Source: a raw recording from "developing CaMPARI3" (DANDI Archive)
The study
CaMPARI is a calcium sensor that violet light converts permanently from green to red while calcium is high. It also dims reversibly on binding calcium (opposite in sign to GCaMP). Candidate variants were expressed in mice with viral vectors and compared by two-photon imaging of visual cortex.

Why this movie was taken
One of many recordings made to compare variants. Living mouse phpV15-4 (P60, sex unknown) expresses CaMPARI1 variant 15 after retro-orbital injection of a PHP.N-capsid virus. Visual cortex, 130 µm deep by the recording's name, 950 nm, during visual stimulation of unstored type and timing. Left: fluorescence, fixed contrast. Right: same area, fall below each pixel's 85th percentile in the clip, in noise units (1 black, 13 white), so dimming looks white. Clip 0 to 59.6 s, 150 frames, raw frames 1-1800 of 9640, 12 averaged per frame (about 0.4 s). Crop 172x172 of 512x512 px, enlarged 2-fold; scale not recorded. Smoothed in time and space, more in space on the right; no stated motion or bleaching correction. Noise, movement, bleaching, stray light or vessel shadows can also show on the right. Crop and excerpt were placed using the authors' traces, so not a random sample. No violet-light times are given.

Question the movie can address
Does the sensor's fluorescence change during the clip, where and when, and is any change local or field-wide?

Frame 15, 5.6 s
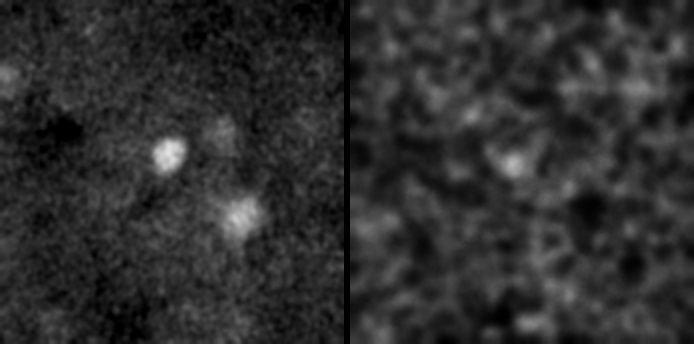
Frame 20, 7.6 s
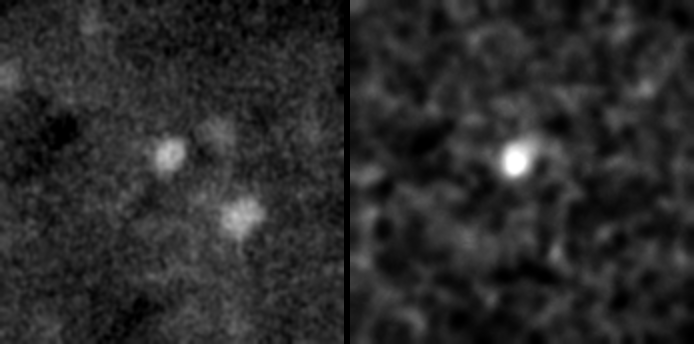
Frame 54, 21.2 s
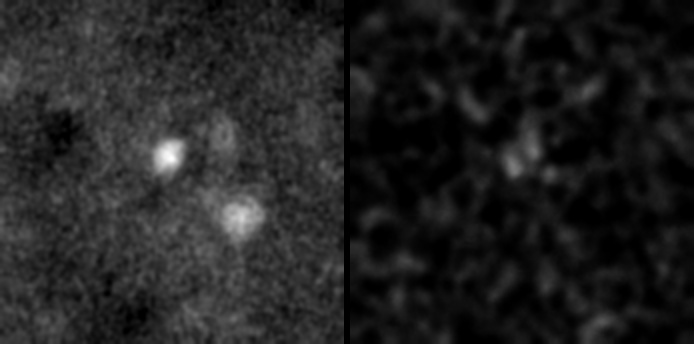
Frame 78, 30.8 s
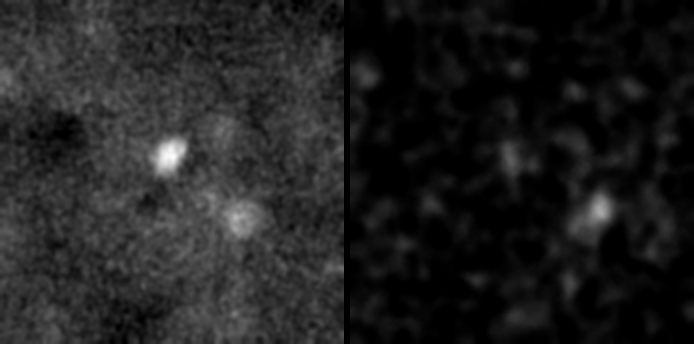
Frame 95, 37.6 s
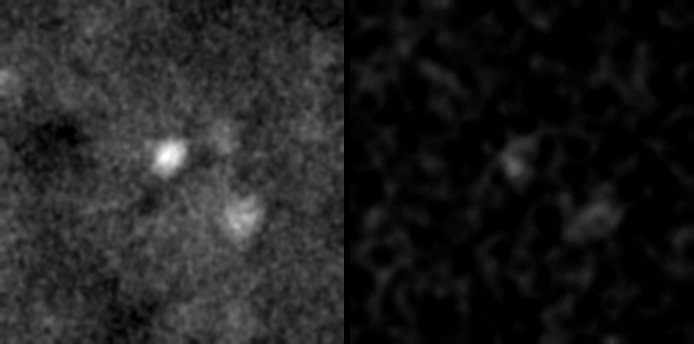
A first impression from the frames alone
Cell-specific dips bottom about 4 s after each shared tissue step begins, later than the tissue's own low. Seen: shared tissue steps begin near 4, 12, 20, 28, 36, 44 and 52 s. The compact soma's large loss is deepest at about 7-8 s, and the neighbour's two losses at 31.2-32.4 and 39.6-40.0 s. All three fall near 3.5-4 s after a step begins, then reverse. The compact soma's small dips at 40.0-40.8 and 55.2-56.4 s, while tissue brightens, share that phase. The tissue reaches its first low at 5.6-6.0 s, about 2 s after onset. Inference: somata may integrate calcium through a roughly 4 s drive and recover when it ends, as 4 s on and 4 s off trials would predict, while the tissue signal is a transient at onset. The two small late dips could instead be stimulus-offset responses. The notes treat the rhythm and the somatic drops separately and do not point out this common phase. Few events and temporal smoothing limit confidence.

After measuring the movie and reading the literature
Two neurons' dimming bottoms after the tissue's
In this one recording the tissue dims every 8 seconds, and two neurons' three largest dips bottom about 4 seconds after a step begins, later than the tissue's low, but only about half of the dips of these two neurons and none of five other recordings show this as a shared timing, so ordinary responses to a 4-seconds-on, 4-seconds-off visual stimulus are the likeliest reading.

The general claim fails its main available test: a shared late somatic phase appears in 0 of 5 other movies. Two decisive tests, stimulus alignment and folding the full recording by direction, could not be run. What survives concerns two neurons in one minute of one recording.

CaMPARI dims as calcium rises. The tissue dims every 8.03 s, bottoming 1.2-2.0 s after each nominal onset in 7 of 7 cycles. The three largest somatic dips are later: the bright soma's at 3.6 s (-17.7%), the neighbour's at 4.4 s (-13.4%) and 3.6 s (-7.1%). Registration and annulus subtraction leave them in place, and annuli bottom at 2.0-2.4 s in those cycles.

Across all cycles, 7 of 14 minima lie 3-4.6 s after onset, against 2.3 expected from circular shifts (p=0.011), though the window was chosen after looking. Later than the tissue low are 13 of 14, against 10.1 expected (p=0.07), which is not significant. Noise on a tissue-shaped signal does not readily produce the median lags, 0.8 s for the bright soma (p=0.02) and 2.4 s for the neighbour (p=0.0005). The lateness belongs mainly to the neighbour: 5 of 7, against 2 of 7 for the bright soma, whose cited 40 s dip is a shoulder of an earlier low at 37.6 s.

Elsewhere the pattern does not hold. In three other movies with some rhythm, 5 of 29 troughs fall in the late window, which is chance, and phases scatter (R=0.25, approximate p=0.16).

The 4 s on, 4 s off stimulus is inferred, not seen. The 9640 frames at 30 Hz fit 40 cycles, and a closely matching protocol used eight directions, five repeats and 4 s gratings with 4 or 8 s gray. Frame counting predicts the tissue fall in two of five other movies, loosely in a third.

The likeliest account (0.65) is ordinary visual responses: early-peaking neuropil, with some somatic responses lasting to grating end. A simple 4 s drive peaks at 3.0-3.8 s, but integration itself is untested. Selection of large spontaneous events (0.25) remains, particularly because the excerpt was chosen for a clear dip. Smoothing acts alike on soma and tissue and cannot make a 2 s lag, but could affect sub-second ones. Blood absorption is not excluded for the tissue signal.

The nearest paper opened, PMC9871923, already reports CaMPARI1 dimming during such gratings; neuropil leading somata is known in striatum (PMC6338468). The CaMPARI3 paper was not found. What is left as new is only these two cells' timing.

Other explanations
1. Spontaneous or variable events, with the largest selected afterwards: 0.25. For: scattered phases elsewhere, 13 of 14 not significant, clip chosen for its clearest dip. Against: 7 of 14 late, p=0.011, and all seven prominent main-movie troughs lie 1-5 s after onset, R=0.77, approximate p=0.016; two cells, cycles not independent.
2. Slow sensor kinetics as a contributor to the lag (can coexist): 0.3. For: CaMPARI1 unbinds calcium slowly. Against: the bright soma bottoms at 1.6-2.4 s in five of seven cycles.
3. Stimulus-offset responses for the two small late dips: 0.1. One is a shoulder of an earlier dip; only 55.2-56.4 s remains.
4. Movement or focus for the large dips: 0.05. Small lateral shifts, but axial movement was not measured directly.
5. Noise moving the minimum within a shared tissue waveform: 0.05 for the neighbour, 0.15 for the bright soma's small dips; tested in a check.
6. Tissue low from monitor light or blood rather than calcium: 0.2. Uniform added light is disfavoured: -0.3 units in the darkest pixels, -5.7 in the 225-260 bin. Blood absorption, which is multiplicative, is not excluded.

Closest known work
NEAREST: PMC9871923 (opened). Same: CaMPARI1, V1, 950 nm, 30 frames/s, drifting gratings, fluorescence decreases during gratings. Differs: different expression route, and no soma-tissue trough timing in the passages read.
PMC6338468 (opened): neuropil rises about 2 s before somatic events and decays faster (median 2.32 against 4.35 s). Same order; differs in striatum, GCaMP6s, microendoscope, no gratings.
PMC6202339 (opened): CaMPARI2 in V1, 4 s grating and 8 s blank, neuropil factor 0.6; CaMPARI1 slower to unbind. No such lag in passages read.
PMC5519560 (opened): V1 neuropil responses to gratings more reliable than neighbouring somata; 0.5-0.6 s stimuli and other indicators.
PMC10570384 (opened): 4 s grating and 4 s gray for jGCaMP7s, 8 s gray for CaMPARI2.
LEFT AS NEW: only the trough times of two neurons and their tissue in one CaMPARI1-variant recording.

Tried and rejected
Rejected: a universal 4 s somatic trough; 'soma later than annulus' as evidence; 40.0-40.8 s as an independent late event. Run: registration, annulus subtraction at three factors, circular-shift null, tissue-plus-noise null, phase pooling over six movies, cycle-length scan, additive-against-multiplicative check, first-order drive. Positive control: the trough finder recovers the tissue low in 7 of 7 main cycles, and at a fixed phase in two other movies. Processing: time smoothing (0.40 s) and 0.4 s bins blur minima by roughly a frame but act equally on soma and tissue, so cannot make a 2 s local lag; they could matter for the 0.4-0.8 s lags. Display clipping is negligible. The excerpt and crop were chosen to contain a clear dip, so the large bright-soma dip is selected, and this could inflate a pattern built on three events. Not run: full recording, stimulus log, direction tuning, axial motion, unsmoothed data.

